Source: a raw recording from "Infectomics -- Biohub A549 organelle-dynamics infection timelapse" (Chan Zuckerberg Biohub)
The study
A collection of live A549 human lung adenocarcinoma cells carrying fluorescent reporters, imaged over time on a light-sheet and label-free microscope, to follow organelles with and without virus. With this marker there are 16 Zika fields (MOI 5, well B2) and 4 uninfected fields (well A2).

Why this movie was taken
It is one of the Zika fields, not chosen for what it shows. Left: fluorescence, green = SEC61B (endoplasmic reticulum), magenta = pAL17 (viral infection reporter). The archive labels the well G3BP1; SEC61B is inferred from the plate name and signal pattern. From general knowledge, not the record, such sensors are anchored in the endoplasmic reticulum and move to the nucleus when cut by the viral protease. Right: label-free phase, same field, one plane. 67 frames, 30 min apart, 3 to 36 h after infection; 0.227 µm per pixel. Fluorescence is a projection that may not span the full cell depth, at gamma 0.7; bright parts can saturate. Bleaching, drift and focus are uncorrected. Fields of one well may overlap.

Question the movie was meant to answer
Do the reporter, the endoplasmic reticulum marker and the cells' appearance change over this period, and if so when and in which cells?

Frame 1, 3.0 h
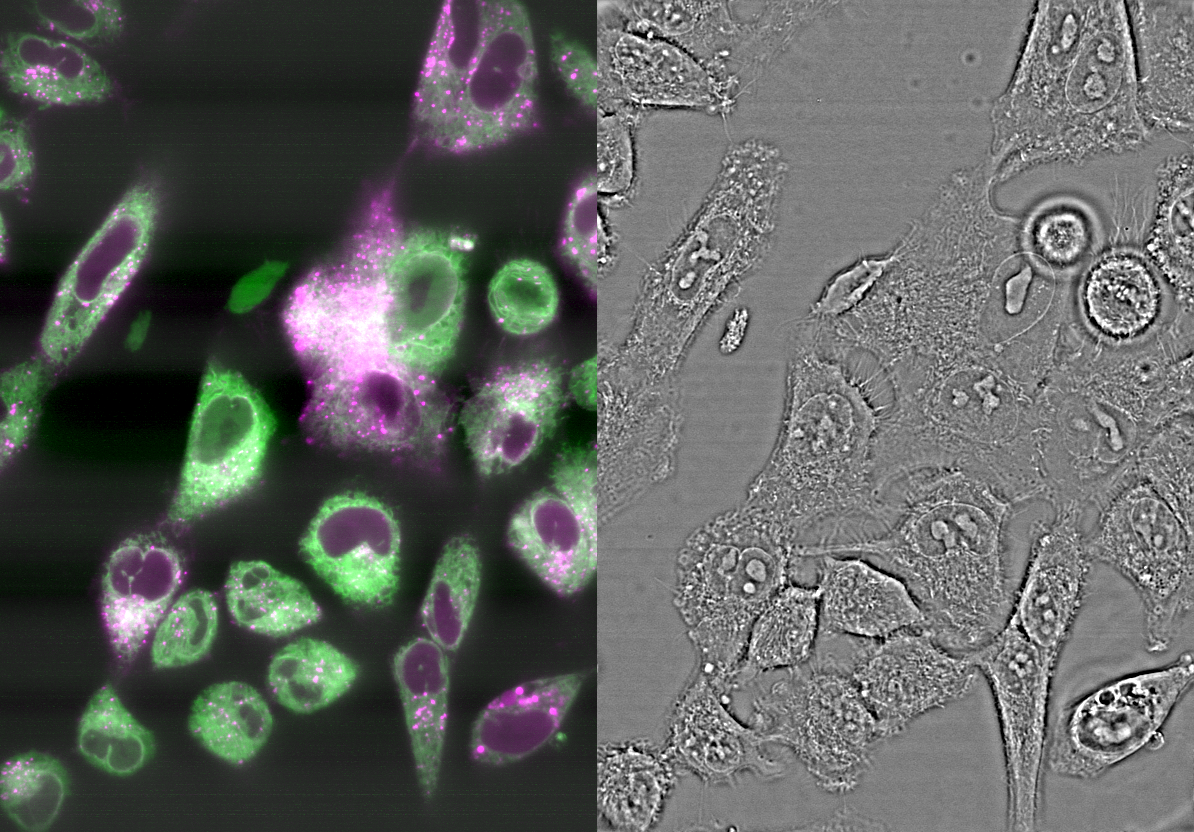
These A549 cells make their membrane and secretory proteins at the endoplasmic reticulum (ER), a network of sheets and tubules continuous with the nuclear envelope. SEC61B, part of the translocon that passes new proteins into it, marks this network. Zika virus depends on the same membrane: in other work, its genome is translated there into a polyprotein, cut partly by the viral protease NS2B-NS3, and ER is remodelled into replication compartments. The reporter should sit on the ER until that protease frees it to enter the nucleus, so the movie asks when this happens in each cell.

At 3 h most cells look structurally intact, with SEC61B forming a perinuclear network and nuclear rims, and phase showing spread cells with distinct nucleoli. Reporter level varies widely, from one very bright cell to neighbours with little, and much of it is in cytoplasmic puncta, perhaps lysosomes or aggregates. Several nuclei already carry weak, diffuse reporter. So early after infection this is more likely baseline leakage or uncut background than protease activity, and only a later rise would count. One rounded cell has ER wrapped around a cleared centre, probably mitosis; a vacuolated cell with large reporter clumps already looks stressed.

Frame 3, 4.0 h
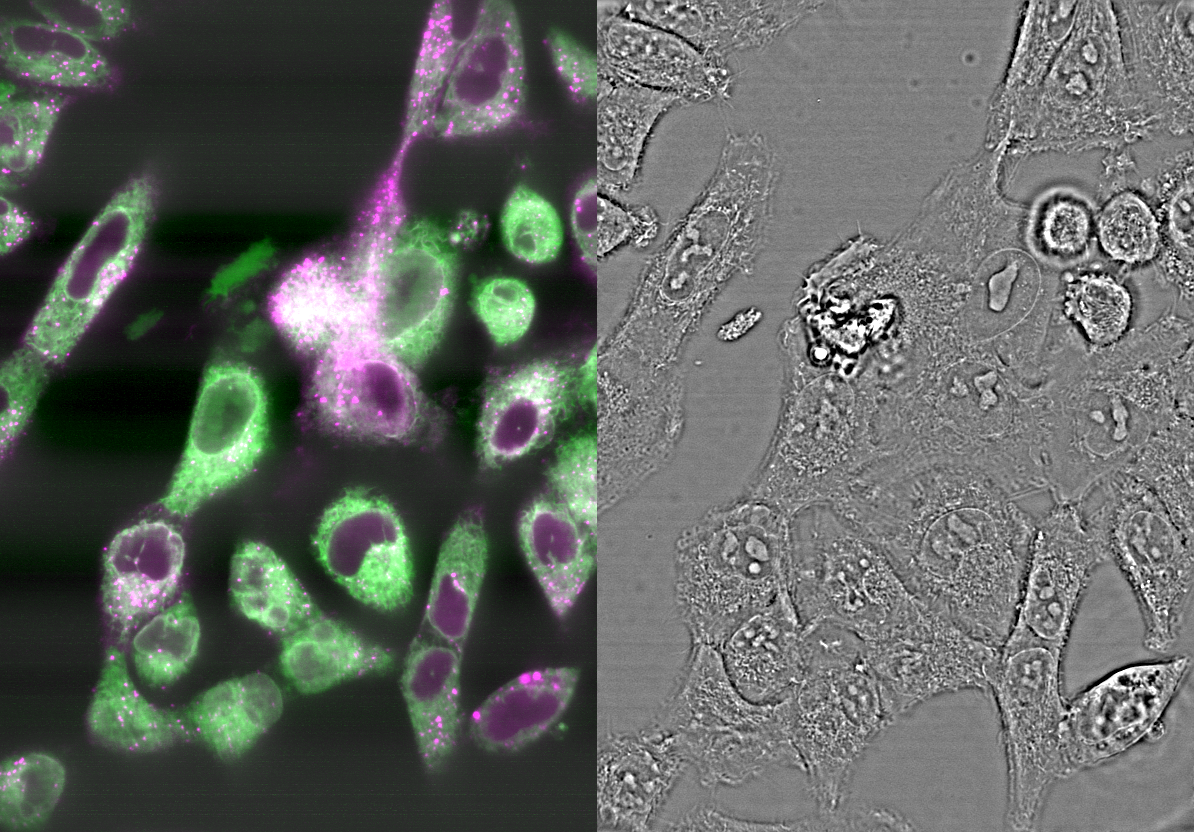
The rounded cell has divided, confirming the suspected mitosis. By 3.5 h it is cleaving, with its two halves still joined by a narrow neck, and by 4.0 h two small daughters lie apart, still rounded. SEC61B fills both, so the ER was shared between them, and smooth cleared areas within it are probably nuclei reforming, since in other cells ER membrane rebuilds the nuclear envelope as mitosis ends. This cell, whether or not virus had entered it, could still complete division.

The small cells in the lower cluster spread and close against one another, ordinary epithelial motility. The reporter shows no sustained nuclear rise in any cell: nuclei keep their weak baseline, and puncta remain cytoplasmic. That fits too little viral protease so far, although it cannot show which cells are infected. The rough phase texture now over the brightest reporter cell is probably drifting debris, seen in the open gap at 3.5 h, rather than that cell dying.

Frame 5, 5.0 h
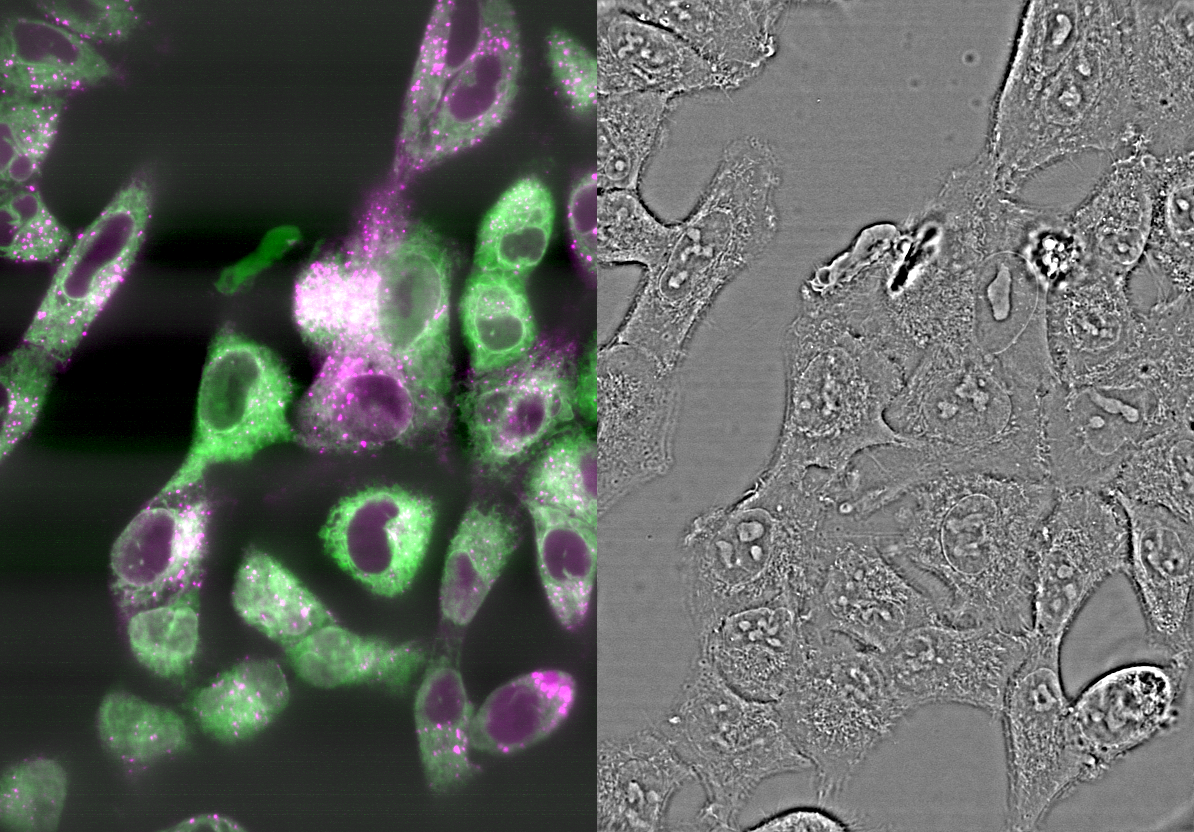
The two daughter cells are returning to interphase. At 4.5 h one already has a smooth nucleus, and by 5.0 h both have flattened against their neighbours, with SEC61B outlining clear nuclei and a network spread around them. This supports the earlier reading that the cleared areas were reforming nuclei, and the ER has regained its interphase layout within about an hour of separation. Beside them, a round body with only scattered fluorescence becomes granular and loses most of that signal, so it is probably a dying cell or cell fragment, though the cause is unknown.

The stressed, vacuolated cell becomes more rounded and refractile, and its reporter clumps gather at one pole. That suggests worsening health or aggregate clustering rather than protease cutting, since its nucleus shows no clear rise. Other nuclei also stay near baseline, so protease activity remains undetected. The rough material has largely left the brightest reporter cell, which remains intact, supporting the debris interpretation.

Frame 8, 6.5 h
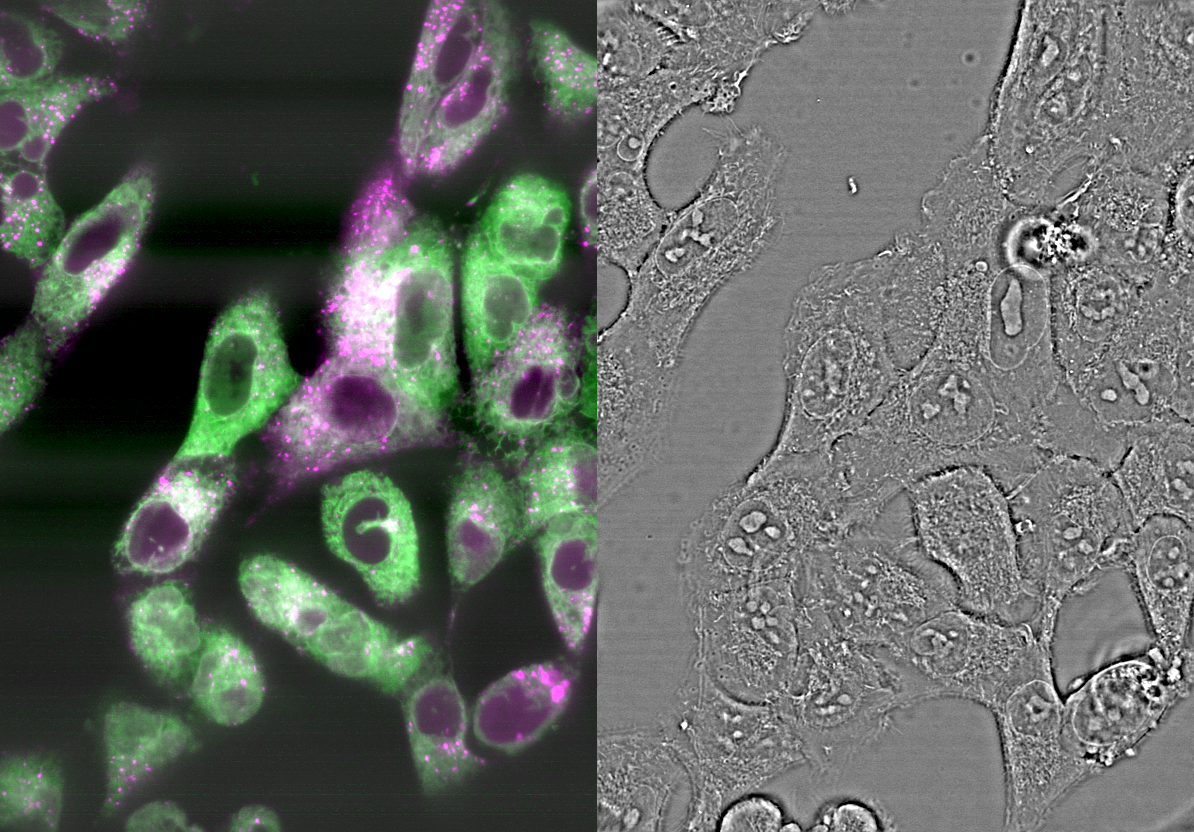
Cells here are still cycling, with no sign yet of viral protease. The rounded cell at the lower edge of the field stays round through 6.0 h and is two rounded halves sharing SEC61B by 6.5 h, a second division. The cell with the kidney-shaped nucleus may be next: an ER-rich fold deepens into its nucleus between 6.0 and 6.5 h, while phase shows its margin drawing in and its nucleoli no longer distinct. In other cells, microtubule motors near the centrosome indent the nuclear envelope just before it breaks down, so this is probably early mitosis. Simple retraction, or virus-driven nuclear deformation, remains possible; the indentation was already present at 5.0 h.

The brightest reporter cell spreads along the open edge, and its dense patch loosens into puncta. Its nucleus does not gain reporter, so this looks like cytoplasmic redistribution rather than cleavage. The stressed cell puts out blebs from 5.5 h but stays attached, fitting continued decline. Other nuclei remain near baseline.

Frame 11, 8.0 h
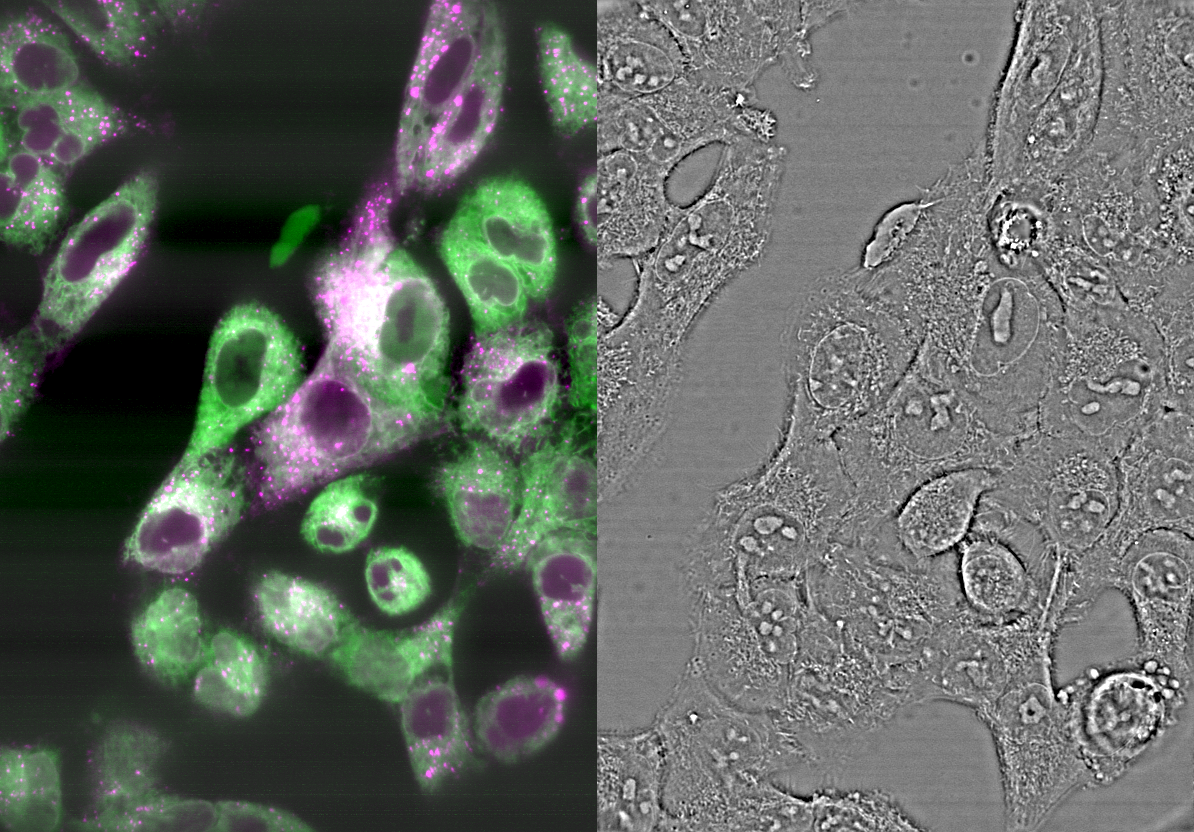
The cell with the indented nucleus has gone through mitosis within an hour, confirming that its ER-rich fold was an early step of division rather than virus-driven deformation. By 7.0 h it is round, fringed by fine retraction fibres, with SEC61B excluded from a central region that probably holds chromosomes and spindle. By 7.5 h two daughters are apart, their ER in coarse strands, and by 8.0 h SEC61B outlines dark compartments again as nuclei reform. Each daughter shows more than one compartment: these may be lobes of one nucleus not yet smoothed out, or separate micronuclei from missegregated chromosomes. The lower-edge daughters bleb at 7.0 h, then flatten.

Reporter shows no sustained nuclear rise, so protease activity is still undetected. The brightest reporter patch is compact again at 8.0 h, so its earlier loosening was reversible, probably following changes in cell shape. The stressed cell stays rounded and blebbed, with smaller reporter clumps.

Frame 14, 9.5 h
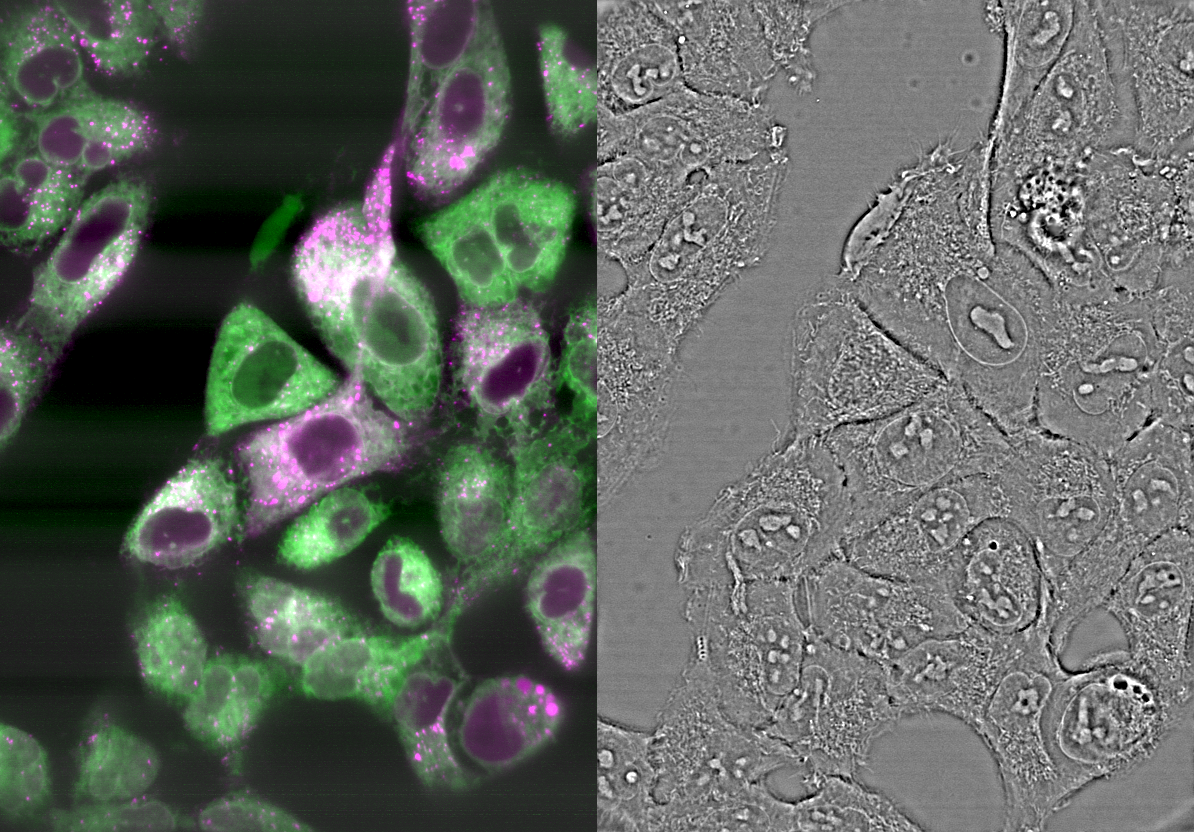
The two newest daughters are completing nuclear reassembly. At 8.0 h SEC61B outlined separate dark compartments in each; by 8.5-9.0 h these have joined into curved, continuous nuclei, and by 9.5 h one is oval and the other still kidney-shaped. This favours lobes of a single reforming nucleus over the micronuclei I raised earlier. Phase shows both cells flattening, with nucleoli returning as ribosome production presumably restarts.

The stressed cell partly recovers, so my reading of continued decline was too strong: its blebs mostly disappear, it flattens, and its nucleoli become distinct. Its reporter clumps grow and lie over phase-dark vacuoles at one pole, so the reporter is probably collecting in lysosomes or similar compartments, not being released by cleavage.

Cells along the open edge rearrange, and a reporter-rich process beside the brightest patch narrows to a punctate strand, consistent with retraction. No nucleus shows a sustained reporter rise, so protease activity remains undetected at 9.5 h.

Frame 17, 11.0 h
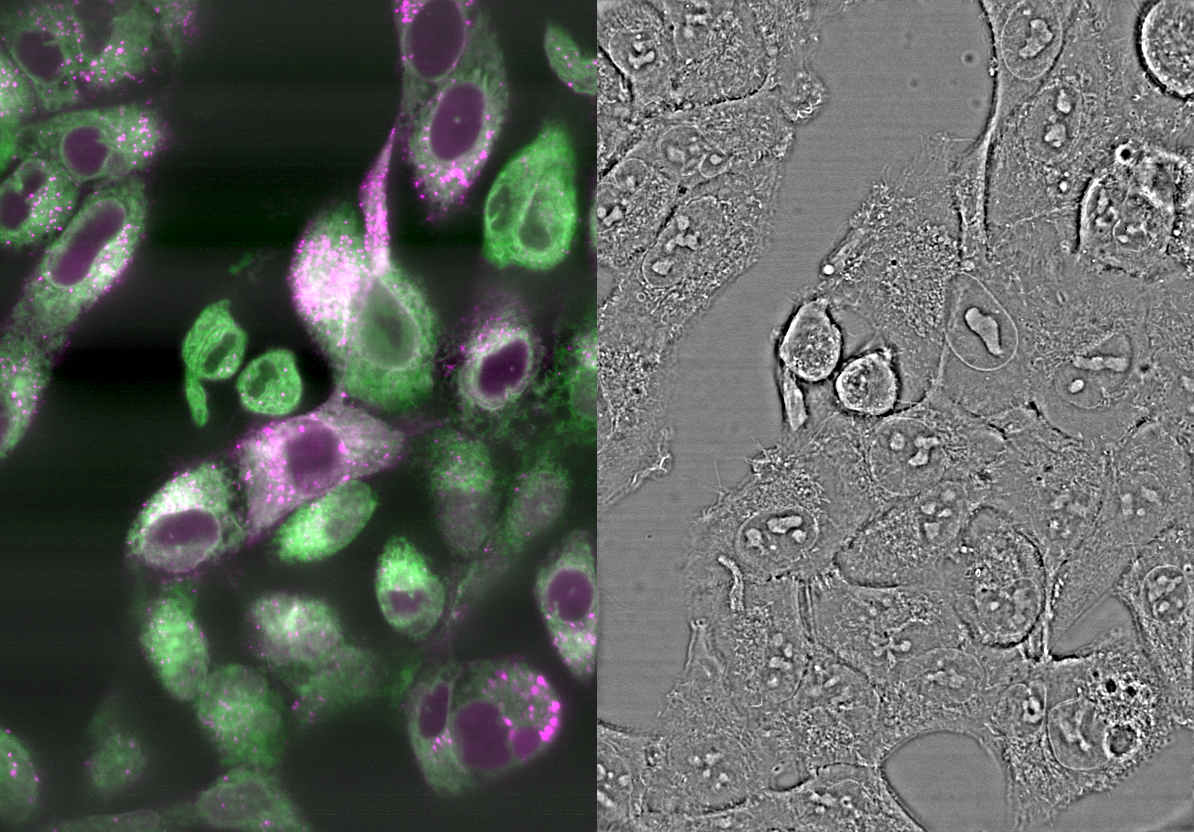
Another edge cell divides, so cell-cycle progress continues with no detectable protease response. The triangular, SEC61B-rich cell, still in interphase at 9.5 h, is round by 10.0 h with retraction fibres holding it to the substrate, and its ER is pushed out around a central clearing. The ER forms a tighter ring at 10.5 h, and by 11.0 h two rounded daughters are apart, each with dark compartments, probably reforming nuclei. One carries an ER-filled tail, perhaps an uneven protrusion during respreading.

The two daughters of the first division now lie so close that they look like one binucleate cell, with no ER-free border between them; they may be tightly apposed, or may have rejoined. Between 10.5 and 11.0 h the pair pulls in its pointed end and becomes compact, with the granular dying body still lying over it. Both nuclei stay outlined, so this could be tail retraction, stress or preparation for mitosis.

The stressed cell's vacuoles enlarge again, so its recovery was only partial. A rounded, reporter-filled body beside its nucleus coincides with one vacuole, fitting vacuolar accumulation rather than nuclear entry. Elsewhere nuclear reporter shows no clear, sustained rise.

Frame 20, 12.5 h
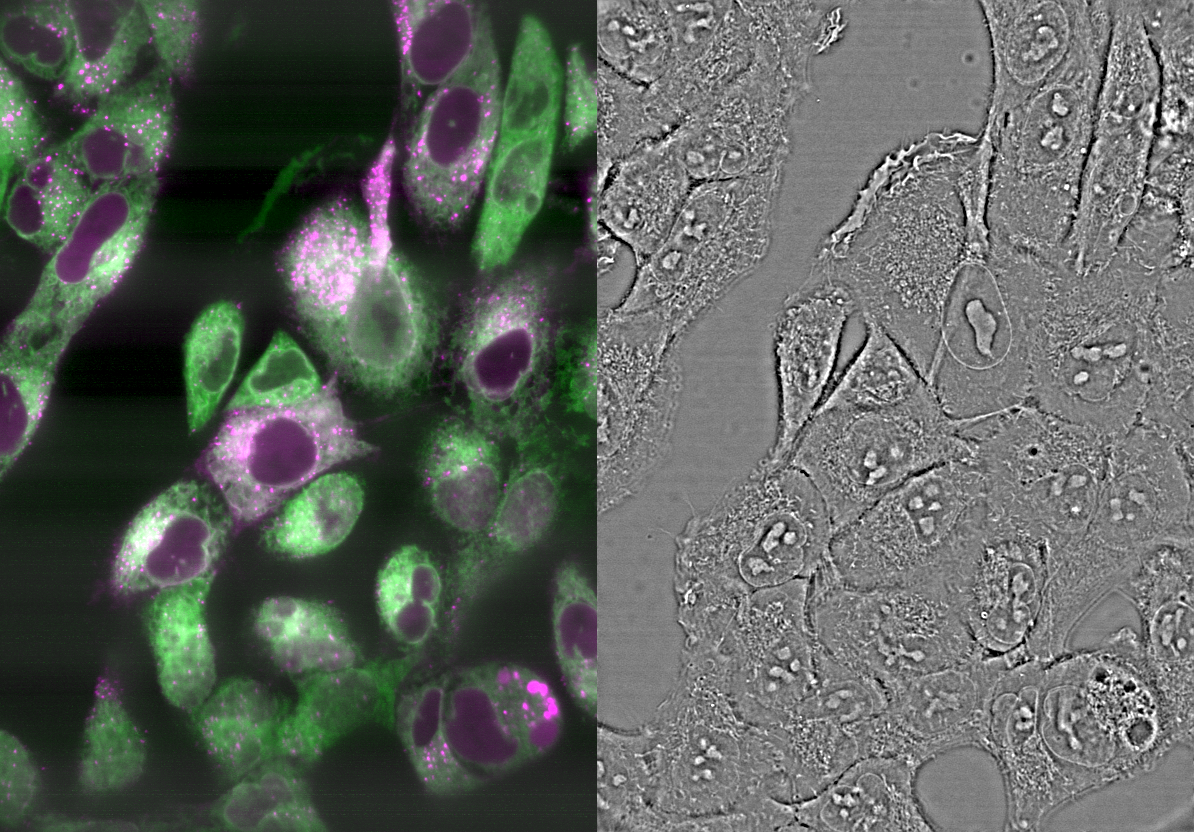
The two edge daughters are rebuilding interphase architecture. SEC61B outlines their nuclei by 11.5 h, and by 12.5 h both cells have flattened, one elongated and the other wedged against its neighbour. The ER-filled tail is gone by 12.0 h, leaving only small fragments beside the cell at 11.5 h, so it was temporary, probably retracted with some material shed.

The binucleate-looking pair of first-division daughters respreads into a long spindle with both nuclei outlined throughout, so its compaction was probably shape change or transient stress, not preparation for mitosis. At the gap, a cell margin folds into a thick ruffle at 11.5 h, flattens at 12.0 h and ruffles again, fitting cycles of actin-driven protrusion and retraction.

One small cell in the lower cluster develops a deeply bilobed nucleus; early mitosis or mechanical indentation could explain this. The stressed cell's reporter stays in clumps over its vacuoles, now larger. In the elongated cell across the gap, nuclear reporter climbs from about 11 h, but at 12.5 h it has only regained its 3 h level. That is worth watching; it does not yet establish viral protease activity.

